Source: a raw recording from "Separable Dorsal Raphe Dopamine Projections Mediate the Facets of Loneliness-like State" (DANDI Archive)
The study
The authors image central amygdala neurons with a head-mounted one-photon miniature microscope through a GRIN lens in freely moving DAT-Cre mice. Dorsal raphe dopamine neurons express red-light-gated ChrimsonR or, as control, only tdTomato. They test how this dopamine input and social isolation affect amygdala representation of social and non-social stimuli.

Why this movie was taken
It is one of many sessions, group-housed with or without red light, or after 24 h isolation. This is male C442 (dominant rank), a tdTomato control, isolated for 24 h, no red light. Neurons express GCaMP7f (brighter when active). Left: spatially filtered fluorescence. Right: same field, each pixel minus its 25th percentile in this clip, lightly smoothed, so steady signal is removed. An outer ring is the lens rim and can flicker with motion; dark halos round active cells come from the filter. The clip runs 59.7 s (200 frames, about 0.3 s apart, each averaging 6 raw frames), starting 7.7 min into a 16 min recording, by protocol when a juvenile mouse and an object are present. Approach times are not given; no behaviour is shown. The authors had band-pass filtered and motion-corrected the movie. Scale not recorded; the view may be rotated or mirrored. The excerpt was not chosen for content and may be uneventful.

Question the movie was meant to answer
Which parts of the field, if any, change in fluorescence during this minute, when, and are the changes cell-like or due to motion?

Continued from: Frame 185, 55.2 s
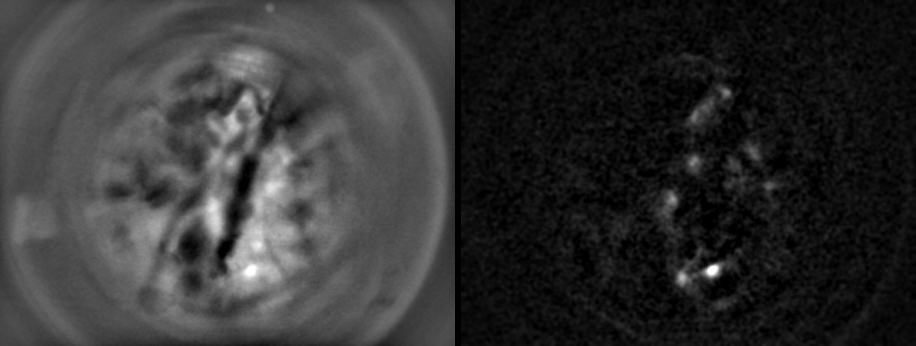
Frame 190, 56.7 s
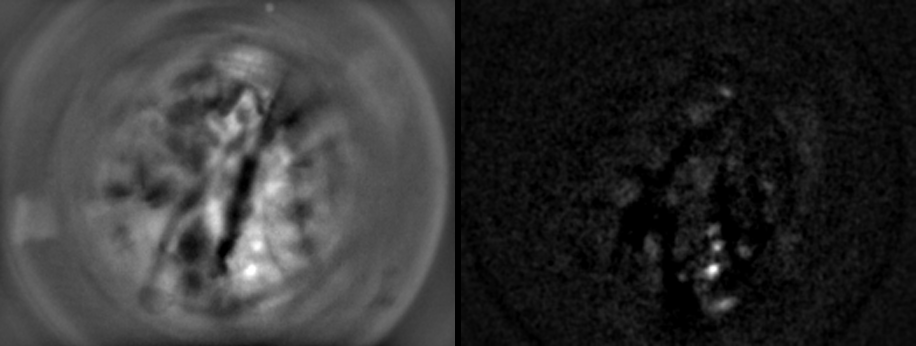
The neuron near the vessel's end stays strongly active while most other cells fall quiet, and one familiar neighbour begins to fire beside it. The dominant soma holds its place and dims only slightly by 56.7 s, so the wind-down noted earlier is very gradual, through residual firing or slow calcium clearance. The tip cell decays steadily and is almost lost by 56.4 to 56.7 s, completing its short burst. Across the vessel, the newer spot, at the site of the neuron that fired twice at 42 to 46 s, peaks by 55.2 s and fades by 56.1 s, and the flank spots fade too.

Between 56.4 and 56.7 s, two compact spots appear in a row along the vessel beside the dominant soma, with a weaker third farther from the vessel. The brighter of the two lies at the site of the repeatedly active cluster neuron, so a further burst of that cell is likely. The other two are uncertain, because the whole tissue loses contrast at this moment: bright tissue flanking the vessel drops below its baseline while the darkest, vessel-like areas lighten slightly. That suggests a focus shift, so persistence is needed to confirm firing.

The elongated streak along the tissue edge rises from 55.5 s and fades after 56.1 s, slowly enough to be either movement or a smeared off-axis cell.

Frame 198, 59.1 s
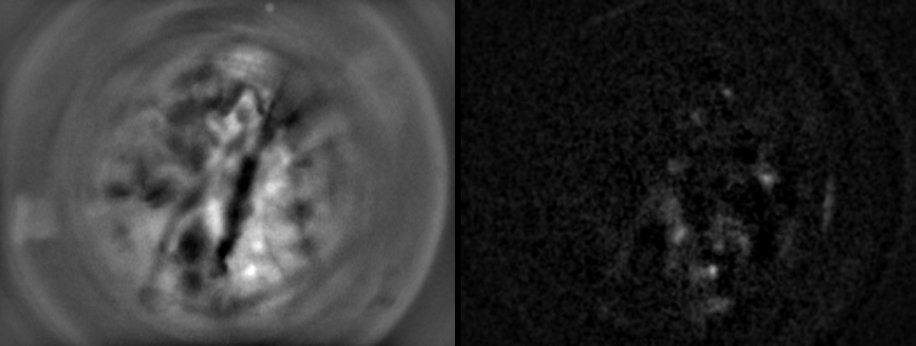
One of the spots beside the dominant cell proves real, and activity then starts to leave the cluster at the vessel's end. The middle cell of the row, the repeatedly active neuron, brightens in place to nearly match the dominant soma at 57.0 s, then halves in about 1.5 s and is weak by 59.1 s, fitting a short burst followed by calcium clearance. It outlasts the loss of tissue contrast, which eases from 57.6 s. The third cell in the row and the spot farther from the vessel fade sooner than it does, so brief firing and a focus shift remain possible for them.

The dominant neuron fades slowly but is still above baseline some seven seconds after onset, so its firing probably tapers or its calcium clears slowly.

Across the vessel, a soft spot strengthens from 58.2 s within a diffuse strip and peaks at about 58.5 s. On the dominant cell's side, farther from the vessel, another becomes clear by 58.8 s and brightens by 59.1 s. Both may be new bursts, though a single-frame pattern of bands at 58.5 s and a thin rim arc at 58.8 s suggest movement, and the strip may include neuropil.

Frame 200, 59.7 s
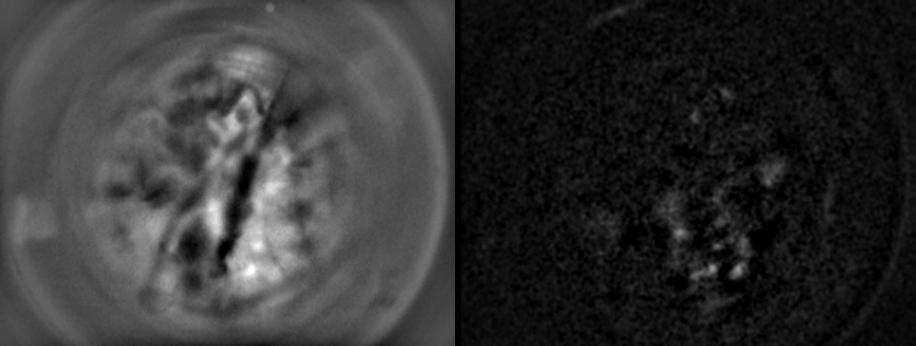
A neuron probably starts firing beside the fading dominant cell, on its side away from the vessel, so the cluster near the vessel's end is recruited again rather than emptying. No compact spot stands there at 59.1 s, but a soma-like one is distinct by 59.4 s and holds through 59.7 s, a fast onset that fits calcium entry during a burst. A softer neighbour brightens with it but is already weaker by 59.7 s; it may be a brief event or out-of-focus light.

The dominant cell stays modestly above baseline, while a small extension toward the vessel could be a dendrite, another cell or a shifted edge. The neuron farther from the vessel dims and blurs, so its burst was probably short, although defocus could contribute. Across the vessel, the soft spot stays weaker than its peak.

One rim streak fades as another strengthens; that could be movement or light from the lens margin, but the unequal changes among the compact spots favour firing in separate cells. The clip ends before the new burst's duration can be judged.

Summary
Central amygdala neurons, mostly GABAergic and locally inhibitory in other work [PMC5364643], fire in sparse, shifting groups here. Firing admits calcium, which brightens GCaMP7f; clearance dims it. One neuron near the end of a probable blood vessel is bright at 0 s and fires again at 6.0–9.9 s. Another, beside the vessel, turns on around 14 s, peaks at 16.2 s and declines smoothly past 25 s. A second strong cell joins briefly at 20.1 s. Activity then moves to the vessel's end, where a cluster builds from 25.5 to 30.9 s and winds down by about 35 s. The network is nearly silent around 38–39.6 s, until one cell fires a short burst at 39.9–40.5 s. The cluster returns from 43.5 s, and one of its neurons dominates from 52.5 s, fading over some seven seconds as neighbours join. Several weak spots remain at 59.7 s. Many sites recur: one cluster neuron brightens about ten times between 2.7 and 57.0 s. These shifts could reflect changing excitation, local inhibition or both. Without behaviour they cannot be tied to the juvenile, the object or isolation.

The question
The movie answers it partly. Compact spots, mainly near the vessel, change throughout the minute. The best cell-like cases stay in place with separate time courses: the long event (from 14.4 s), the short burst at 39.9–40.5 s, the close pair at 30.9 and 46.5 s, and the dominant soma from 51.9 s. Sideways movement explains little, because the corrected field shifts by less than 0.1 pixel. Whole-tissue contrast does fluctuate (high near 10.2, 20–22, 46.5 and 52.2 s; low at the start and near 4.2, 36 and 57 s), so broad patches and the 20.1 s curved band are better explained by focus or blood volume. Several edge and rim streaks (15.9 and 27.6 s; 17.7 and 39.3 s; 28.5, 42.6, 52.2 s) jump up within a few frames, decay over one to several seconds, lie along the rim and do not closely follow the contrast changes. Two sites repeat. They may be off-axis neurons smeared by lens astigmatism, known to grow toward the edge [PMC10838304]; movement is not excluded, especially for thin, brief rim arcs (36.0, 58.8 s). Other weak spots remain ambiguous, and nothing shown links activity to stimuli.

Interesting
1. Decay differs by cell and tends to repeat within a cell: half-times of 0.9–1.2 s in one pair member, 1.5–2.7 s in its partner, 2.4–3.3 s in the tip neuron's four strong events, and about 7 s in the long event, whose fall fits one exponential. GCaMP7f in mouse cortex halves within about 1.2 s [PMC10060165]. Cell-specific calcium clearance, buffering or firing habits could explain this. I am fairly confident of the differences, but not of the cause. Slice recordings with imaging of the same cell types could separate firing from clearance.

2. Neurons around the vessel's end become active repeatedly, with staggered onsets (25.5–30.9, 43.5–51.3 and 51.9–59.7 s). One of them brightens at 2.7, 7.2, 13.2, 18.6, 25.2 and 31.2 s, then again from 45.0 s. They may share a local input, or this cell may be intrinsically rhythmic. Confidence is moderate, since good focus there could favour detection and one minute is short. Tracking cells over the full session against time-shuffled data would test this.

3. Two adjacent cells rise almost together at 30.9 and 46.5 s and then decay at different rates, though each also fires alone (20.1 s for one; 25.2 and 50.1 s for the other). This favours a shared input on some occasions over mutual inhibition. Confidence is moderate, from two joint events. More events across the session, and paired recordings or single-cell optogenetic stimulation in slices, could test it.

